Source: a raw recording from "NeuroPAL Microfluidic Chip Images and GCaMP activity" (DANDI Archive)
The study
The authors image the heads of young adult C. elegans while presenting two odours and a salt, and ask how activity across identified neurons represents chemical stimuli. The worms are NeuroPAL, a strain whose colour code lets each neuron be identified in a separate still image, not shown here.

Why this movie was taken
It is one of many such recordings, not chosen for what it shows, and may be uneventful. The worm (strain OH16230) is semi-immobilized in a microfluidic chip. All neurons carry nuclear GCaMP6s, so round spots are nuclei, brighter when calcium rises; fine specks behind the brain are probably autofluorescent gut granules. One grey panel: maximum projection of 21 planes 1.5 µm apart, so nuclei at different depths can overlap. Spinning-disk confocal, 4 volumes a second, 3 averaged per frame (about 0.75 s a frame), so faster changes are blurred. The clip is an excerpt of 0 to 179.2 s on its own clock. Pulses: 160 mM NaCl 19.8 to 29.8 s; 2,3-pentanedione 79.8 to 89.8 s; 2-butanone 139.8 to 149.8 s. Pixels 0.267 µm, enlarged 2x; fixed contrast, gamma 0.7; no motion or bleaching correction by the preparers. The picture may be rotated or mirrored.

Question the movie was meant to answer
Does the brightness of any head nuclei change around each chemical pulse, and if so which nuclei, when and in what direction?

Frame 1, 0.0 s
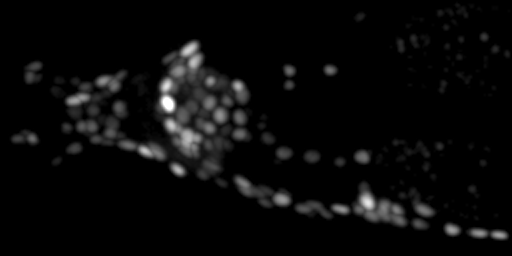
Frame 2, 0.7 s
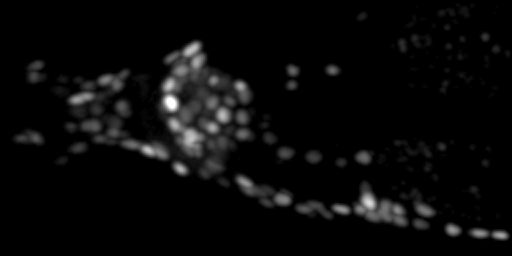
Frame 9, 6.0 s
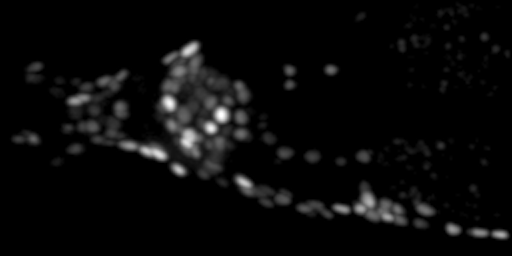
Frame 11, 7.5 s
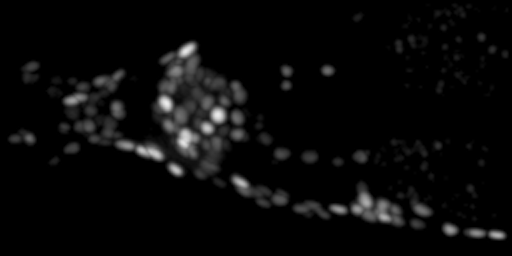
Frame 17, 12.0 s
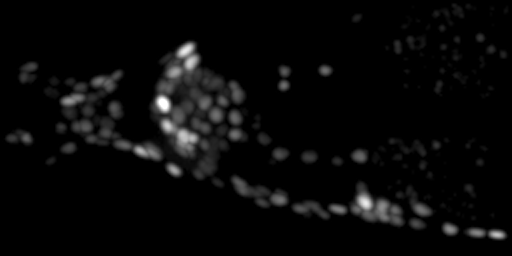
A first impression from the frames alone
A trio of neurons precedes the switch into the alternative state, apparently including the first bout. Seen in frames: the trio is bright just before the pair rises in bouts 2, 3 and 4 (34.5, 71-73.5 and 116-118 s) and dims as the pair peaks. On re-reading, all three are also bright at 0.0 s, just before the first bout, and dim by 4.5 s, so the order extends to a bout the notes did not count. The small dorsal and dorsal-rear cells ramp for about 10 s before some switches. Established: spontaneous forward/reversal alternation is known in immobilized worms. Inference: a slow ramp before a sudden transition could be a build-up signal that predicts reversal-like onset rather than a command neuron following it. It could also be a readout of the declining first state.

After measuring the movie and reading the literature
Two neurons build up before each brain-state switch
In one nearly still worm, two small unidentified head neurons brightened before all four timeable flips of the brain into a probably backward-moving state and then dimmed, but five other worms showed no matching pair, and whether the two cells cause the flip is untested.

Naming the cells, reading unprojected volumes and perturbing the cells could not be done, and a search for the same pair in five other worms found none. The claim is therefore about two unidentified cells in one worm.

This worm's brain enters, five times, a brief state in which a mid-rear pair and ventral cord nuclei brighten while front and dorsal-edge nuclei dim. That it is fictive reversal is inference from position and established knowledge.

On drift-corrected traces, two of the three named cells precede the pair in all four bouts that can be timed: their rise begins 2.7-5.9 s before the pair leaves baseline at 34.0, 71.8, 115.6 and 160.3 s. In three bouts a slow creep is already above noise 10-17 s before the pair by a noise-based criterion. They peak within about a second of pair onset and have dimmed by the time the pair peaks. Bout 5 is weak, with almost no slow ramp. Bout 1 is cut off by the clip start: the cells are bright and falling while the pair climbs, which fits but shows no lead. Every threshold crossing of their mean was followed by a switch. Of 141 spots they rank first and second, yet after correction only the small dorsal cell is significant (p=0.013; dorsal-rear 0.21), and templates from bout 2 recover neither. The third cell also peaks at 93 and 142.5 s without a switch and is rejected.

Could the preparation of the movie have produced this? Projection can mix depths, but local background is flat and the two cells are apart from the pair; one neighbour may add to the small dorsal plateau. Averaging to 0.75 s blurs order below about a second, so the peak order relative to pair onset is not resolved, while leads of 2.7 s or more are. Nuclear calcium is slow and could delay the pair's apparent onset. Excerpting removed the lead-in to bout 1. Neither cell saturates.

Meaning is open. A first-state cell's decline predicts the switch about as well within bouts, so the ramp may only report a fading state. The variable ramp argues against a fixed trigger threshold. Chemicals do not explain the ramp at 60-71 s.

The nearest opened paper, PMC13246447, already reports forward-active cells including RME, which ramps through runs, and shows that activating RME or AUA promotes reversals; PMC6624016 predicts switches in immobilized worms up to 30 s ahead. What remains new is small: an extra jump at the switch in two cells that may already be named there.

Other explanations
1. Readout of, or disinhibition by, the fading first state (about 30%, not exclusive of the best explanation). For: in the 15 s before onset the two cells anticorrelate with first-state cells (r -0.57 to -0.94); dorsal_top predicts the switch equally well within bouts and starts to fall at 33.0, 69.7, 111.7, 157.5 s, before the pair. Against: bleaching also makes first-state cells fall, which inflates their AUC in bouts 4-5; pooled over bouts with raw brightness they predict poorly (0.53-0.60) while the two cells keep 0.90 and 0.86. Not excluded.

2. Build-up signal that triggers the switch (about 10%). For: lead in 4 of 4 timeable bouts. Against: peak at rather than before onset; ramp height and length vary (a plateau lasting a few seconds in bout 3, about 10 s in bout 4, almost none in bout 5), so no fixed threshold; no perturbation.

3. Chemical response (under 5% as whole cause). Bout 2's ramp overlaps NaCl and bout 5 follows butanone, but bout 3's ramp (about 60-71 s) and bout 4's slow rise (about 98-112 s) are away from pulses, though the latter begins 8 s after pentanedione ends.

4. Imaging artefact (under 5%). See full report; some light from the neighbour at (220,80), bright at 100-120 s, may enter the small dorsal plateau, but dorsal-rear shows the same plateau and is well apart.

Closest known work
NEAREST: PMC13246447 (Neural sequences underlying directed turning; passages opened). Freely moving worms; forward-active cells with varied dynamics. RME rises monotonically through forward runs; activating RME or AUA raises reversal frequency, silencing either does not change reversal probability. Same: forward-state ramp ending at a reversal. Differs: named cells and many reversals there; unidentified cells in one immobilized worm here. Left as new: at most an added jump at the switch in two cells, which may turn out to be cells already described there.

PMC6624016 (passages opened): immobilized whole-brain data predict motor-state switches up to 30 s ahead. Same: pre-switch information under immobilization. Differs: population model; no two-cell ramp in the passages read.

PMC8439659 (passages opened): immobilization changes correlations and gives cyclic population dynamics; AVA transients at reversal.

PMC13661047 (passages opened): AVA, RME, SMDD, SMDV clusters; no pre-AVA ramp in the passages read.

PMC12768384 (passages opened): forward/reversal switching model with signal neurons feeding a core group.

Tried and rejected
- Automatic state clustering of the main movie picked bleaching and gut-granule trends; switches were timed from the pair instead.
- Template matching in the other worms and a template-free score gave no matching pair; replication is not claimed.
- The "trio": the third cell also peaks without switches.
- An earlier per-cell p of 0.005 was at the floor of its test and uncorrected for 141 spots; replaced by the family-wise test in a check, which only small dorsal passes.
- 3-SD onset times for the pair's second cell and for first-state cells in bout 5 depend on slow trends and were not used.
- Naming cells (AUA, AVH/AVJ, RME) by position.

